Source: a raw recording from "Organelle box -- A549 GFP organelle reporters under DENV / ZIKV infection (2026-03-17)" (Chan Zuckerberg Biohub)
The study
Live A549 human lung adenocarcinoma cells, each well carrying one GFP-tagged organelle marker (NPM1, H2BC21, ACTB, SLC3A2 or G3BP1), were imaged in 3D every 6 h on a spinning-disk confocal, in two uninfected replicate wells, a dengue-infected well and a Zika-infected well per marker.

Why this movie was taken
It is one of 9 ACTB fields from dengue well C3, part of a collection that allows organelle reporters to be compared across infected and uninfected cells; it was not chosen for what it shows. Left: GFP-tagged ACTB (actin cytoskeleton marker), maximum projection that may not span the whole cell depth, gamma 0.7, brightest parts may saturate. Right: label-free phase reconstructed from brightfield, one plane. Five frames at 0, 6, 12, 18 and 24 h after the first frame; filming began a few hours after virus was added, exact delay and dose not given. 0.353 µm per pixel, each panel about 210 µm wide. No channel reports which cells are infected. Cells can move, divide or detach unseen between frames; bleaching, drift and focus are uncorrected. Fields of one well may overlap and are not independent replicates.

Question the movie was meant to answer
Do the ACTB-GFP signal, cell shape and cell number change over 24 h in a dengue-exposed well, and how does this compare with uninfected and Zika wells?

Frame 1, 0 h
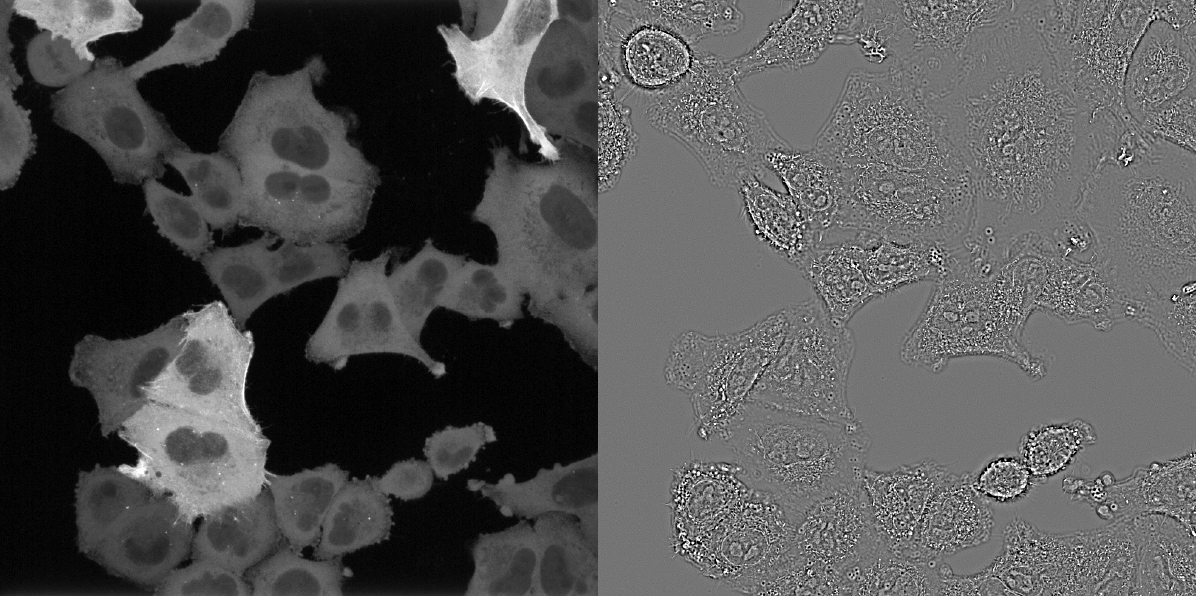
These A549 lung epithelial cells hold their shape through actin, which cycles between soluble monomers and filaments that push the edge outward, bundle into contractile cables and anchor the cell at adhesions. ACTB-GFP labels both pools, so a diffuse signal does not mean that filaments are absent. Dengue virus enters by endocytosis and replicates on ER membranes. In another human cell line, drugs that disturb actin reduced its entry, and actin was also needed for its release (PMC2930870). The time course asks whether actin, shape or cell number shifts as infection proceeds.

Now the cells are mostly adherent and well spread, in loose islands with open space between them. Most show an even cytoplasmic haze around darker nuclei, probably monomer plus unresolved fine filaments. A few much brighter cells show a taut cable along a free, inward-curved margin and fine spikes or retraction fibres at their edges, as expected of cells pulling on their adhesions. That brightness probably reflects uneven reporter expression; a broad flat cell in the phase image has almost no GFP, so dark areas are not always empty. Several cells have paired or lobed nuclei, suggesting earlier failed divisions.

The population is already dividing: a rounded cell beside a strongly labelled one has no nuclear shadow but a thin bar that excludes ACTB-GFP, most likely chromosomes lined up at metaphase. Two compact cells at the tip of the lower island could be newly divided or poorly attached. Nothing here identifies infected cells, and with virus already added, this is not a pre-infection baseline.

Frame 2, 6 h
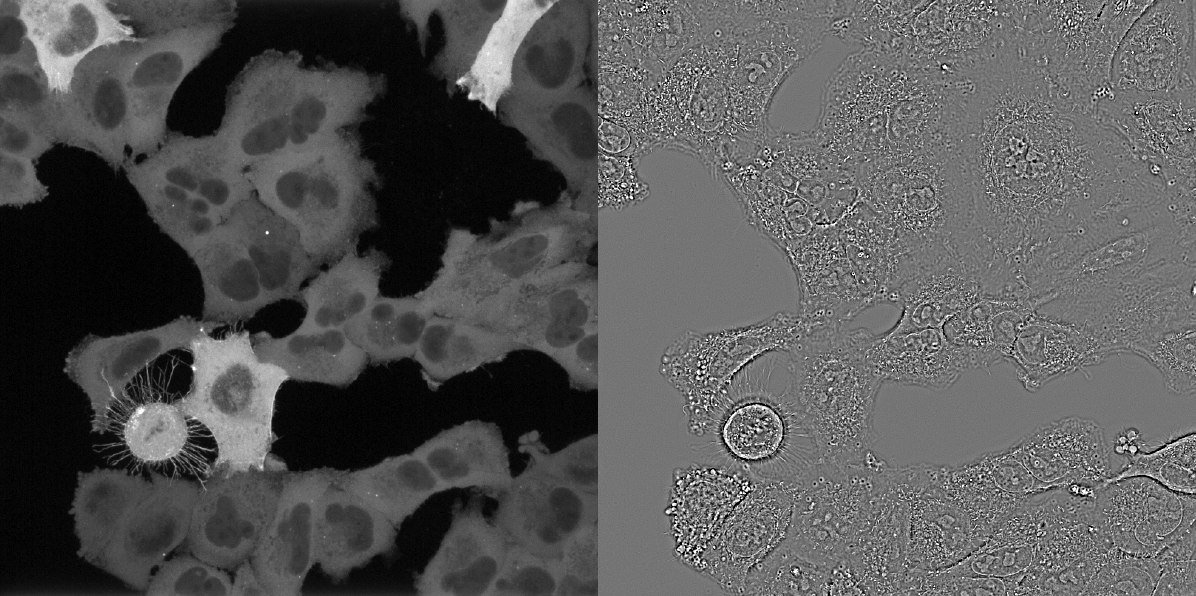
One of the strongly labelled cells has pulled its body into a sphere to divide. In mitosis, cells generally loosen most adhesions while cortical actomyosin tension and osmotic pressure round them up. An irregular bar that excludes ACTB-GFP lies across the middle of the sphere where an interphase cell would show a round nucleus, most likely the chromosome plate. The cell stays tethered by dozens of radiating, partly branched ACTB-GFP-positive retraction fibres, which trace its former spread footprint; in other cells such fibres guide the spindle and lead the daughters back over that footprint (PMC7614879). Its smooth, unblebbed outline also speaks against death. Its bright neighbour is still spread, with a large interphase nucleus and a taut, inward-curved free edge.

Elsewhere, cells are spreading and closing gaps, and labelled cells now cover about 65% of the field, up from 54%. The cell that was rounded at metaphase is gone and flat cells with clear nuclei lie there, consistent with a completed division. The two compact cells at the lower island are no longer seen as such, and flat cells now occupy that area, so they probably spread, although six hours is too long to track identity. The middle cells have also packed into a more continuous band. This active spreading argues against widespread actin collapse, and nothing here is specific to dengue.

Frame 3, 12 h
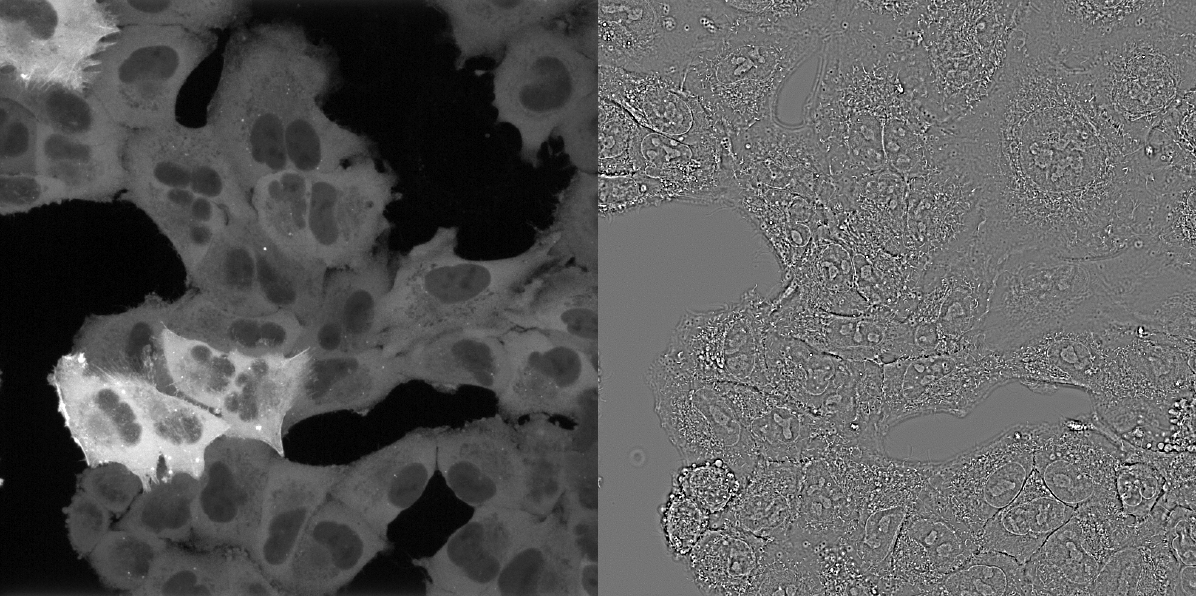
The strongly labelled cell that was in mitosis has divided or left mitosis and respread. Its radiating retraction fibres are gone, and a broad, flat body with an ACTB-GFP-rich outer margin occupies that footprint and holds two nuclear groups. Its strongly labelled neighbour, which was in interphase, has also changed: it now contains two facing clusters of small nuclear lobes. Two cells have thus become two bodies with four nuclear groups, so the neighbour probably passed through mitosis as well, unseen between frames. The lobes suggest envelopes re-formed around scattered chromosomes, as happens when chromosomes lag or the plate is uneven. No clear border separates the two groups within either body, so the daughters may simply be pressed together, may still be finishing cytokinesis, or may have failed it.

Around them, cells have spread and migrated until the middle band joins the lower island, leaving smaller gaps, consistent with working protrusion and adhesion. At the left end of the lower island, two compact, granular cells sit where one granular cell lay, perhaps daughters or stressed cells. In the lower-right opening, the phase image shows a flat cell with a large nucleus and no visible ACTB-GFP, so that dark space is occupied. The strongly labelled cell near the upper right is no longer there, having moved away or detached. None of this identifies infection.

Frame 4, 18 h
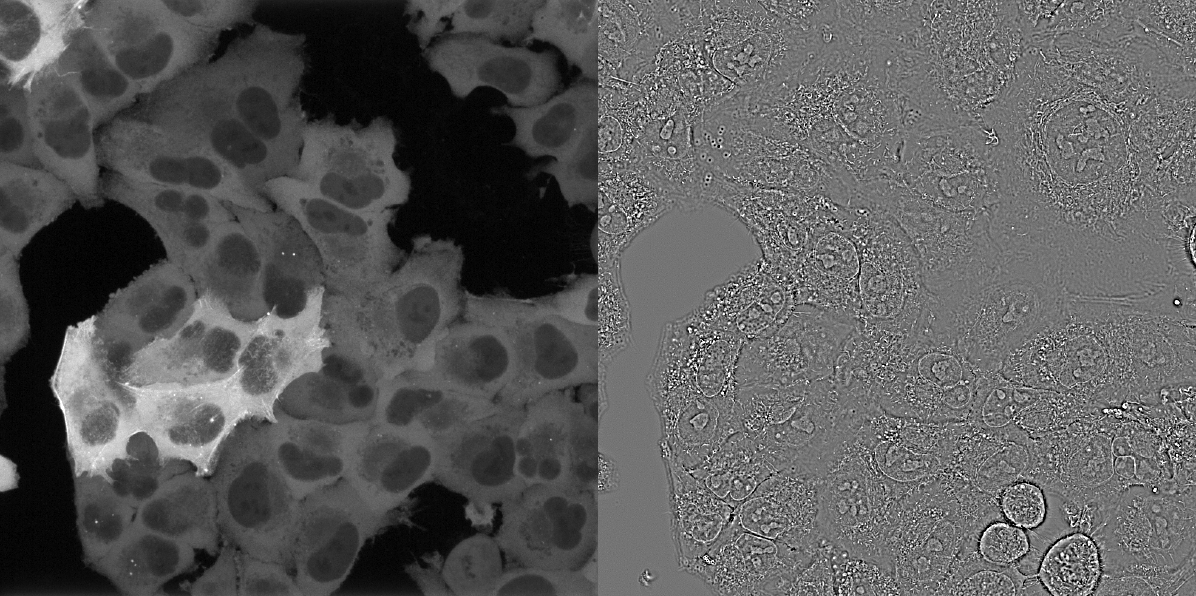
The strongly labelled cells are now in what looks like interphase. Their clustered nuclear lobes have given way to four larger, mostly smooth nuclei, as expected when envelopes expand and micronuclear lobes merge after mitosis, though a small satellite nucleus persists. An ACTB-GFP-rich border and a step in brightness now set one nucleus apart in its own tapered cell, so cytokinesis succeeded at least once; the other three nuclei still lack clear borders.

Around them, migrating and spreading cells have sealed the gap between the middle band and lower island and narrowed the left one. The compact granular cells at the island's left end are gone, and flat cells lie there, favouring respreading daughters over dying cells.

Division is also under way at the lower-right opening. The larger of three rounded cells there, about 21 µm across, contains a bar that excludes ACTB-GFP, most likely a metaphase plate. The other two are smooth, touching, equal in size at about 16 µm, and have no visible GFP. They lie where an unlabelled flat cell lay at 12 h, so they are probably its newly separated daughters, although the division itself was not seen. A ragged ACTB-GFP-positive fragment nearby could be debris from a dying cell or a retracting piece of a neighbour. Infection cannot be inferred from any of these cells.

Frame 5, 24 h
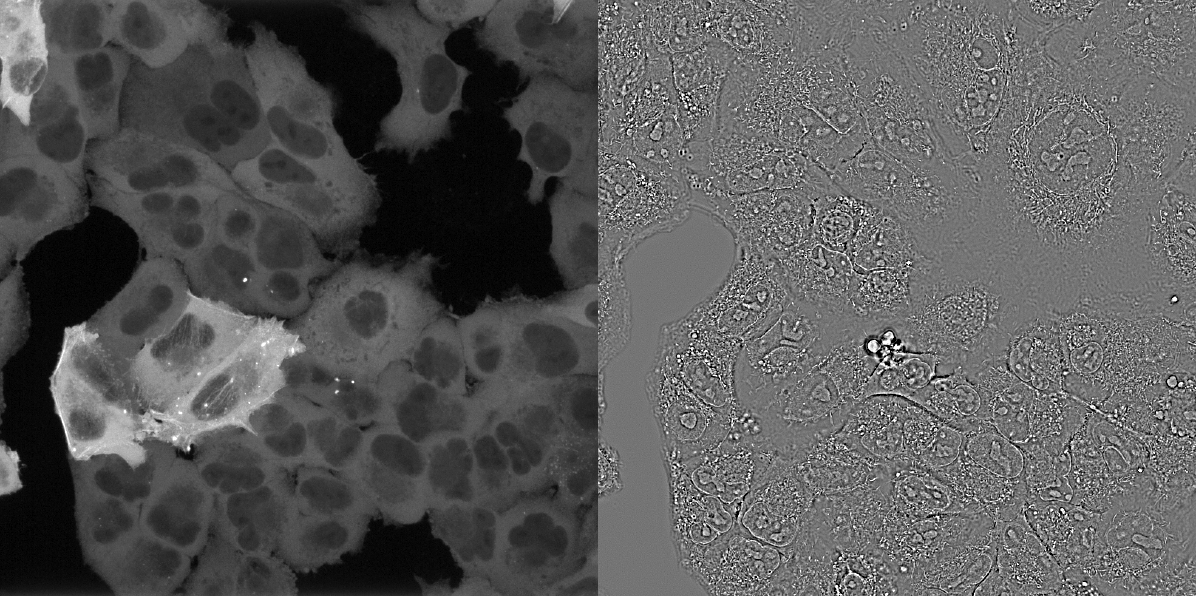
The strongly labelled group has probably lost a cell while the survivors strengthen their actin. Only three strongly labelled nuclei are distinct where there were four, and the bright area has shrunk by about a third. Refractile blebs sit at the right tip, with a second, smaller cluster beside ragged ACTB-GFP-positive remains near the group's lower middle. Death is the likely reading, although a cell could have moved beneath its neighbours. The remaining cells show straight ACTB-GFP bundles across at least two nuclear shadows, more extensive than at 18 h, probably stress fibres or an actin cap; the projection cannot say whether they lie above or below the nucleus. The border that enclosed one daughter at 18 h persists as a clear seam. Bright puncta are no more numerous overall but crowd into a smaller area, some near the blebs, so they may be actin-rich debris or clumps.

In the middle band, four mostly smaller nuclei in compact cells occupy the place of two larger ones, so division is likely, though unseen. At the lower-right opening the metaphase cell and the touching pair are gone; flat cells, some GFP-poor, fill part of it, consistent with respreading after division.

Cells still spread, form bundles and probably divide, with no field-wide actin collapse by 24 h. Nothing in this field shows which cells, if any, are infected.

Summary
A549 cells use actin filaments to push their margins outward, contractile bundles to hold them taut, and a tense cortex to round up for division. At 0 h they formed loose islands, mostly with a diffuse ACTB-GFP haze that probably mixes monomer with unresolved filaments. Division continued through the movie: rounded cells with a bar that excludes ACTB-GFP, most likely metaphase chromosomes, appear at 0, 6 and 18 h. The 6 h one was strongly labelled and tethered by retraction fibres. By 12 h the fibres were gone, and it and its bright neighbour had become two bodies with four lobed nuclear groups, so both probably divided. By 18 h these were four larger, smoother nuclei, one in its own bordered cell. At 18 h a touching pair of unlabelled round cells was probably newly divided. Meanwhile the islands merged into a nearly continuous sheet. At 24 h only three bright nuclei were distinct, beside refractile blebs and ragged remains, so one bright cell probably died, while straight actin bundles crossed the nuclear shadows of others.

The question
Cell shape changed: isolated, tapered cells became packed neighbours, and labelled cells grew from 54% to 79% of the field (unlabelled cells occupy much of the rest). Cell number rose: nuclei in the lower half went from roughly 18 to over 30 by eye, through division and perhaps migration into view. ACTB-GFP was locally reorganised in the strongly labelled cells, and the median signal per labelled area fell about 16% between 0 and 24 h, with no collapse.

Compared with one field from each uninfected well, one more dengue field and two Zika fields, none of this is specific to dengue. Labelled cover also rose in the uninfected fields (48 to 85% and 54 to 92%), where rounded, dividing cells also occur. Median ACTB-GFP changed by −8% and −3% in the uninfected fields, about +1% in the other dengue field, and −3% and −22% in the Zika fields, with bleaching and focus uncorrected. One difference may matter: at 24 h several cells in the other dengue field carry rings of large vacuoles around the nucleus, which neither uninfected field shows then and this field lacks. The Zika fields contain more rounded, granular or blebbing cells at 24 h, but are also more crowded. ER-derived vacuoles are known in Zika infection of other cells (PMC9555206); here the link to virus is a guess. These are single fields, infected cells are unmarked and there is no pre-infection frame, so an effect of dengue is neither shown nor excluded.

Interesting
1. A giant, flat, GFP-poor cell persists throughout while shifting by about 20 µm. Its oval nucleus, roughly 26 µm across at 6 h and over 30 µm from 12 h, holds large, irregular nucleoli and is ringed by granular organelles from 6 h, more sharply by 18–24 h. It may be polyploid or senescent; a virus-induced ring is only a guess, and focus affects its sharpness. Confidence is high that it persists, low on cause. Test DNA content, β-galactosidase, dsRNA and an ER marker.

2. The upper-middle group holds a cluster of about five small nuclei at 6 and 12 h. By 18 h a border separates a two-lobed nucleus from a neighbour that keeps about three small nuclei, still there at 24 h. This could reflect missegregation or failed cytokinesis, inherent to A549 or promoted by the reporter; lobed nuclei also occur in the uninfected fields. Multiple nuclei are fairly certain, origin is not. Film H2B with a membrane marker every 5 min, including untagged cells.

3. The left gap keeps a smooth, inward-curved margin while narrowing from 12 to 18 h, then changes less. Cells may share contractile tension along it as well as crawl. Confidence is moderate for the shape, low for mechanism. Laser-cut the edge, or inhibit myosin II or Arp2/3.

